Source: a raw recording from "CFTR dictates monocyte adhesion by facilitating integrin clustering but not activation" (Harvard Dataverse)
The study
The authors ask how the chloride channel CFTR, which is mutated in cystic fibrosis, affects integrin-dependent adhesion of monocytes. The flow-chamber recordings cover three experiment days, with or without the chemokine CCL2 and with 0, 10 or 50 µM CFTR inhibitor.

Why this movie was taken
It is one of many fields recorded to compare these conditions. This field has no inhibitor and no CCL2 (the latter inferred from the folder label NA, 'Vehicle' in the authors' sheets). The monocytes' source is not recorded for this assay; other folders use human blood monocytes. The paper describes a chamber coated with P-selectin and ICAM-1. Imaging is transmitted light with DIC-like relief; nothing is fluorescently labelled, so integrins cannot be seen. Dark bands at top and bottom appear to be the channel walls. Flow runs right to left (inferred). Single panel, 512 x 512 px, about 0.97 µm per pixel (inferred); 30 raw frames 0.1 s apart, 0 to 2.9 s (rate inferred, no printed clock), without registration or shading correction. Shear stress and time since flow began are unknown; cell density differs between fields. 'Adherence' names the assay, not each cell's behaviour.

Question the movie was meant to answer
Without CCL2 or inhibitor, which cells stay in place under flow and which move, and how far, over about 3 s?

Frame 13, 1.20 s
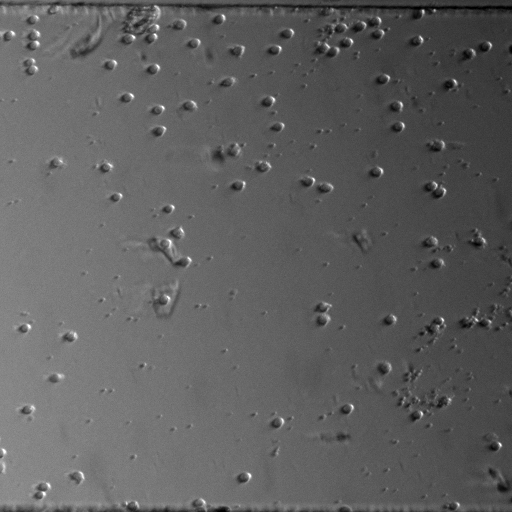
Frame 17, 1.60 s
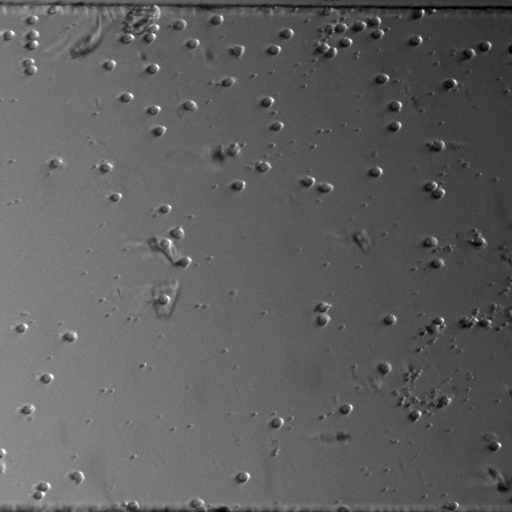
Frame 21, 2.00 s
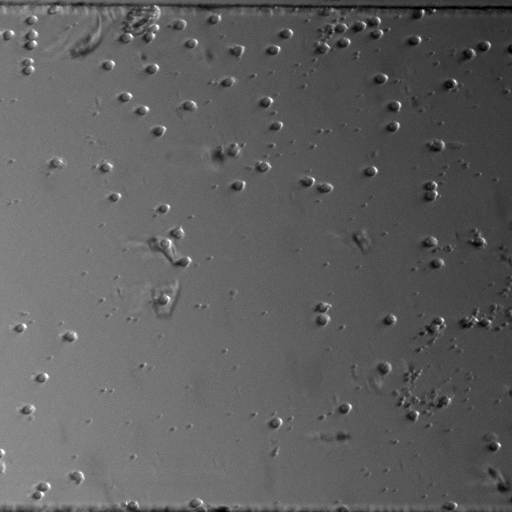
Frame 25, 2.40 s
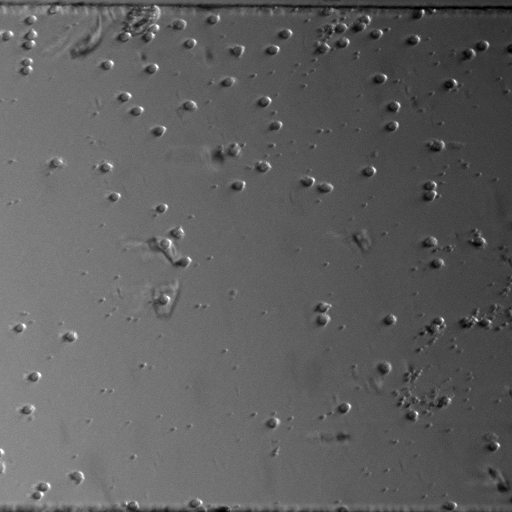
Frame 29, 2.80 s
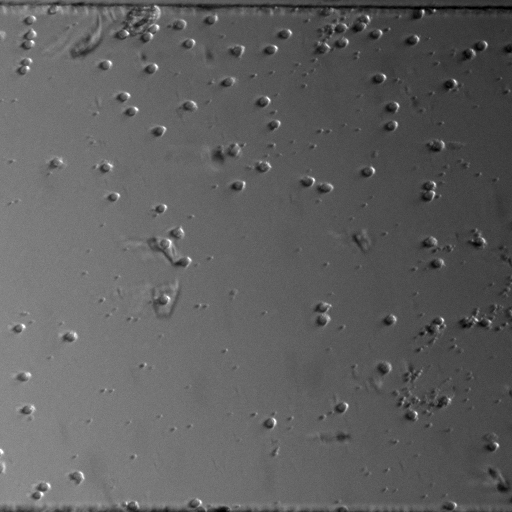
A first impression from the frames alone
Held monocyte leaves the floor as a free cell reaches it. Seen: this monocyte creeps slowly until 1.9 s and is gone at 2.0 s. The notes record a free cell closing at about 2 mm/s and two tracks running downstream. Established: a collision, or the fluid pushed by a close passer, adds brief load to selectin or integrin bonds. Inference: a weakly gripped monocyte can be knocked off by another cell, so adhesion counts would depend on how many cells are in the stream. This matters here because cell density differs between fields and could mimic a change in integrin adhesion. One coincidence cannot prove cause.

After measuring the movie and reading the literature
A drifting cell may knock another loose
In one flow-chamber recording, a slowly creeping monocyte left the chamber floor in the same tenth of a second that a fast free cell reached it, and two side-by-side tracks then ran downstream from that spot; this was one event among about 27 close passes.

The tests come first, because the strictest does not settle the cause. Keeping each passer's row and randomising its time, at least one of three releases coincides with a pass with probability 0.067; randomising row as well gives 0.013. Passer height and contact cannot be tested in one view at 10 frames/s. Density dependence was not tested.

What is seen is one event. An isolated monocyte creeps at about 3.4 um/s for 1.9 s without speeding up. A free cell enters from the right in frame 19 and, at about 2 mm/s, reaches it along its own row in frame 20. In frame 21 the cell is gone, and a double streak runs from its place to the left edge; both halves stand out from other frames (z 8.7 and 8.1), though the gap between them is faint. Two cells leaving side by side is the best reading.

The count limits the claim. About 27 cell-passes came within 8 px in row across six movies, and one went with a release. Of three clear in-field releases, two had no upstream passer: main (330,53), one frame earlier, and one cell of a triplet in NA field 4. No other movie repeated the event (0 of 5).

I judge passer-triggered release of this one cell about 75% likely. A spontaneous release is the main rival. A flow surge is weaker: another cell and perhaps an edge object also left at frame 19, and the mean rolling step rose slightly, but the median did not and the rise recurs at frames 28-29. That collisions change adhesion counts in this study is not shown.

The edge patch where the passer's streak begins steps at frames 19-20 while a control does not, so the passer may itself have just let go. This is inference.

Could the data handling have made it? Frames are raw, unregistered and unduplicated, with no brightness step. Motion blur within each exposure makes the streaks and hides order below 0.1 s. The single projection could make an overhead pass look like a hit. Only 3 s were excerpted, so rare releases are few. The background subtraction cannot explain the disappearance, which is visible in raw frames.

The nearest paper opened, PMC3281875, follows tumour cells colliding with adherent neutrophils; what remains here is one case of the held cell leaving the floor. The source paper could not be opened.

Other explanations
1. Spontaneous release coinciding with a pass (~17%). For: 2 of 3 releases had no passer; row-kept time shuffle 0.067; 26 of 27 passes did nothing. Against: one-frame coincidence on the same row.
2. Flow surge releasing several cells (~5%). For: main (330,53) and the right-edge object also leave at frame 19; mean rolling step -0.42 px in frames 19-20 against about -0.31. Against: median step flat (-0.20 to -0.25); the same mean recurs at frames 28-29, without a seen release.
3. The lower streak is not the released cell but part of a wider or defocused passer (~3%, overlaps rival 1). For: weak reversal between streaks. Against: only one pair of rows in frame 20, and the cell is missing in frame 21.
4. Close pass without solid contact: cannot be told from collision at 10 frames/s with no height.
5. Splice, drift or focus artefact: excluded.

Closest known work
PMC3281875 (opened at passages), the nearest: side-view flow study of a tumour cell approaching, colliding with, aggregating with and detaching from an adherent neutrophil. Same: a flowing cell meets a held leukocyte and local shear changes. Differs: it is the tumour cell that leaves the neutrophil; no release of the held cell from the floor was seen in the passages read. What is left as new is one filmed case of a held monocyte leaving as a passer reaches it.
PMC4928115 (search entry only): rolling neutrophils jump when a tether breaks, a passer-free route.
From memory only, untested: multiparticle models of rolling leukocytes (King and Hammer); collision-induced detachment of bacteria and colloids. Searches found no direct report.

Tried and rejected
Against the reading: row-kept time shuffle 0.067; 26 of 27 close passes without release; 2 of 3 releases without a passer; 0 of 5 other movies repeat it; mean rolling step slightly raised in frames 19-20.
A ~9 px hop of a held cell (373,22) under a passer looked like a second effect, but in frame 23 it was still 87% at its old place although the passer crossed early in that frame; an earlier pass at frame 12 did nothing, and hops of 5-11 px were flagged elsewhere. Not counted.
Track ends in other movies were mostly threshold losses or edge exits. The first step measure missed the hop, so track positions were used. Raw fraction in frame 20 (0.842) is confounded by creep, since frame 16 gives 0.852; it is not used.
Limits of the count: streaks were found by threshold and listed partly by hand, so faint passers may be missed; height is unknown.

